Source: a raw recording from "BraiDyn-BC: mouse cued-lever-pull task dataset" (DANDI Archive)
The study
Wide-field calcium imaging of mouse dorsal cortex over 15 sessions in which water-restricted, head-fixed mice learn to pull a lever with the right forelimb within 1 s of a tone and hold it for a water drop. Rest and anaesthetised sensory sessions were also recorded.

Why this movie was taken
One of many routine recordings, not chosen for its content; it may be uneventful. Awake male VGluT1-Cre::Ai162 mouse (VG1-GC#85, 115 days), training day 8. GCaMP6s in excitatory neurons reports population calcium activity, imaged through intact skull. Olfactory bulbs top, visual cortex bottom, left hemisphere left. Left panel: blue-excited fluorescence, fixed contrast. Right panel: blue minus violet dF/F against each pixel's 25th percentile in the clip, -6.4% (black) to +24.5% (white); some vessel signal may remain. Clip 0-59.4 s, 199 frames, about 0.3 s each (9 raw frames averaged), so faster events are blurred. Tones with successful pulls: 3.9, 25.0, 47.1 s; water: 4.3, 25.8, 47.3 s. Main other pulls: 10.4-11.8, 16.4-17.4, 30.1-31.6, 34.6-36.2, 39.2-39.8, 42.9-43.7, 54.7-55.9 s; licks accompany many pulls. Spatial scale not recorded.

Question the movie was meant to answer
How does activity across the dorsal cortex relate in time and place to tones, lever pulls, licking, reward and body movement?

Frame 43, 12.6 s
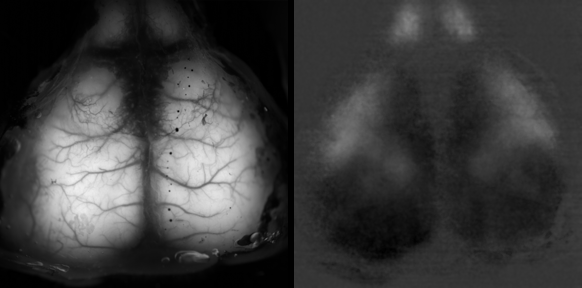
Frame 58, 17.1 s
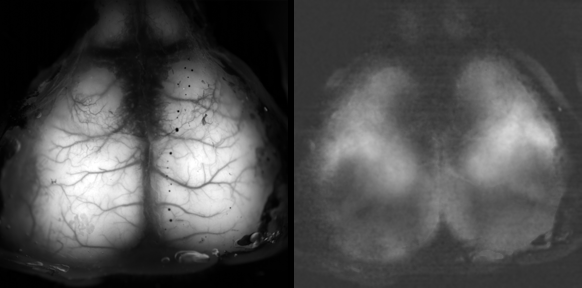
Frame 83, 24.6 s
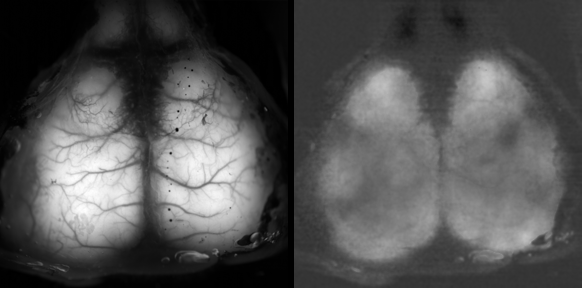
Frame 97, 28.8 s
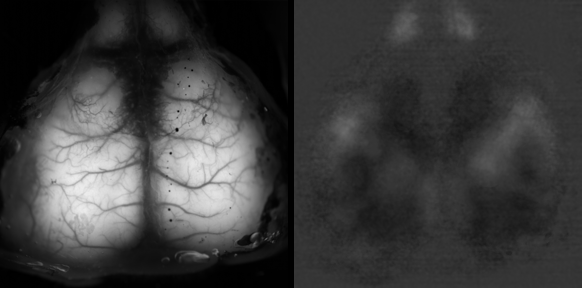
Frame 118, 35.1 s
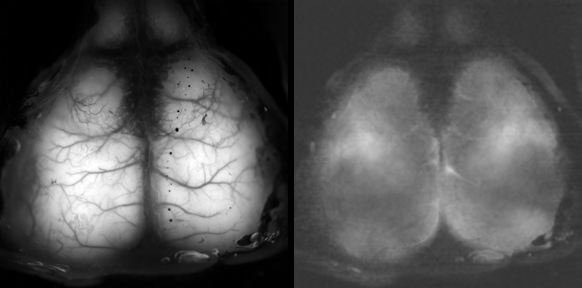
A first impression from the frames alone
A paired anterolateral frontal focus lights up more than 1 s before a tone and persists to it, on the trial where licking precedes the pull. Seen: at 23.7 s two crisp anterolateral frontal patches are bright while limb and right barrel cortex are at or below baseline. The frontal emphasis persists at 24.6 and 25.2 s as the rest of cortex rises, with dark olfactory bulbs. These patches lie in front of and lateral to the medial strips that precede other pulls (9.9, 39.0, 54.3 s). At 24.6-25.2 s the vessels are dark lines, not bright outlines, which favours tissue fluorescence over vessel signal. From the logged events, licks start at 25.3 s, before the lever moves at 25.7 s. Established: anterolateral motor cortex holds preparatory activity for licking in mice. Inference: this may be a lick-preparation or reward-expectation state, separate from the medial frontal-barrel network. It may instead be leftover mouth activity from the preceding bout, or recovery from the lull. This is one event.

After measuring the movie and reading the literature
Paired frontal patches before a lick-first lever trial
Two mirror-image patches at the front outer edge of a mouse's cortex lit up about two seconds before a tone that the mouse answered by licking before pulling; one trial in a second mouse did the same, but the patches also appear when no licking follows.

What could not be tested comes first: no face video was available, so mouth or jaw movement during the event is unknown, and area names are inferred without atlas registration.

The event itself is real. After three brief lever touches ending at 21.5 s, limb and visual cortex flare and subside. At 23.1 s two mirror-image patches at the front outer edge of the cortex rise from baseline, reaching 11.4% and 11.2% at 23.7 s, while medial frontal and limb cortex sit near 1-3% and right barrel cortex is below baseline. Posterior visual cortex is also active. The patches stay bright to the 25.0 s tone, but the rest of cortex catches up, so the selective focus lasts about 1.2 s. Blue-only signal, image shift and non-brain patches argue against a processing artefact; frame averaging only blurs timing to about 0.3 s.

Does it mean lick preparation? The mouse licked at 25.3 s and pulled at 25.7 s. Of 21 tones in four task movies, the two trials in which licking led the pull by 0.4 s or more have the two highest pre-tone values. The second, in another mouse, glows for about 2 s before a lick at 51.5 s. That is one independent match, and the definition was post hoc.

Other measurements weaken it. Of 17 foci starting off-lick, 12 were followed by a lick within 2.5 s, against 49% by chance (p = 0.055; 0.018 and 0.12 at other thresholds). Two other lick-led onsets rank 36 and 41 of 44 about 2 s ahead, and lick lead does not correlate with contrast. The same mouse at rest, without tones or water, shows 12 foci, 7 of them after its last logged lick. In the main movie lateral frontal activity also tends to follow bouts. Long quiet periods slightly raise the contrast, both lick-first trials had them, and tones come only 3-4 s after the last lever movement.

My reading (inferred, about 60%) is a recurring orofacial-premotor state, recruited in waiting or lick anticipation but also without either. Covert face movement is the main rival (about 30%). The dataset paper does not report it in the parts read. The nearest known result is focal ALM activity before delayed licking in wide-field imaging (PMC8285666). What I did not find in print is a link to tongue-before-forelimb order in a lever task, and here it rests on two trials in two mice. The deposited face video and remaining sessions could settle it.

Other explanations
1. Unlogged mouth, jaw or face movement during the wait (about 30% as main cause; untested). For: the lick sensor sees only spout contact; in this movie AL minus medial frontal is raised 0.3-1.5 s after bout ends (3.48 vs 1.13 shifted, 99th percentile, n = 13); lateral frontal bands follow pulls at 11.8 and 36.2 s. Against: the post-bout contrast effect is absent or reversed in the other three movies (percentiles 0.44, 0.00, 0.04), although AL minus medial frontal is raised in rec_16131094 (1.00); the load sensor is low at 22-26 s (0.5, 0.6), but need not register the jaw.

2. Spontaneous network alternation unrelated to the task (about 8%). For: 12 foci at rest; 3 weak ones under anaesthesia. Against: the two highest pre-tone values fall on the two lick-first trials (post hoc).

3. Leftover bout activity or simple recovery from the lull (low). Leftover is ruled out: AL is at baseline at 22.8 s. AL rises while medial frontal, forelimb and barrel still fall at 23.1-23.4 s.

4. Subtraction, vessel or motion artefact (under 2%).

5. Tone anticipation as such (low). Only 5 of 21 tones have pre-tone contrast of 2.5% or more. Tones come 3-4 s after the last lever movement, so pre-tone timing is partly built in. Long quiet raises contrast weakly (rho 0.32, p = 0.036) and both lick-first trials followed long quiet (3.7, 5.8 s).

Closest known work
NEAREST: PMC8285666 (opened, passages). Wide-field imaging in a delayed-lick task: delay activity is widespread and movement-related, but in trials without jaw movement becomes localised to ALM, causally needed for licking. Same: focal anterolateral frontal activity before a lick. Differs: lick task with a whisker cue, left hemisphere, jaw filmed; here a lever task, both hemispheres, before an unpredictable tone.

PMC6693889 (opened, passages): ALM units become active seconds before expected reward; one class leads lick rate by about 1.2 s. Single units, virtual corridor.

PMC9671502 (opened, passages): wide-field activity predicts self-initiated lever pulls and licks seconds ahead; no ALM focus on lick-first trials in the passages read.

PMC7332290 (opened, passages): wide-field ALM signal tracks tongue movement and contributes most to predicting trial outcome; cued licking.

PMC10255067 (opened, passages): ALM mouth-field neurons active around spontaneous licks and forelimb pulls.

PMC6859494 (abstract only): tongue-jaw M1 in licking.

LEFT AS NEW: only the possible link to tongue-before-forelimb order in a lever task, resting on 2 trials in 2 mice.

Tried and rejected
- Leftover calcium: rejected, AL at baseline at 22.8 s.
- Subtraction or motion artefact: rejected.
- General rule that contrast scales with lick lead: not supported (rho 0.12, p = 0.45).
- General rule that foci predict licks: suggestive only, p = 0.018, 0.055, 0.12 at three thresholds.
- General rule that AL follows bout ends: for contrast, main movie only.
- Pre-onset contrast by circular shift: percentiles 0.97, 0.90, 0.99, 0.88, but raw AL is not raised (0.00, 0.25, 0.47, 0.09), so on average that contrast reflects the other areas being quieter.
- In the last 0.9 s the main event falls to rank 7 of 44 by contrast, because the rest of cortex has risen.
- One noise estimate (1.2%) used a poorly placed box and was replaced by non-brain patches.
- Alignment between mice used hand-set bounding boxes, not the atlas.

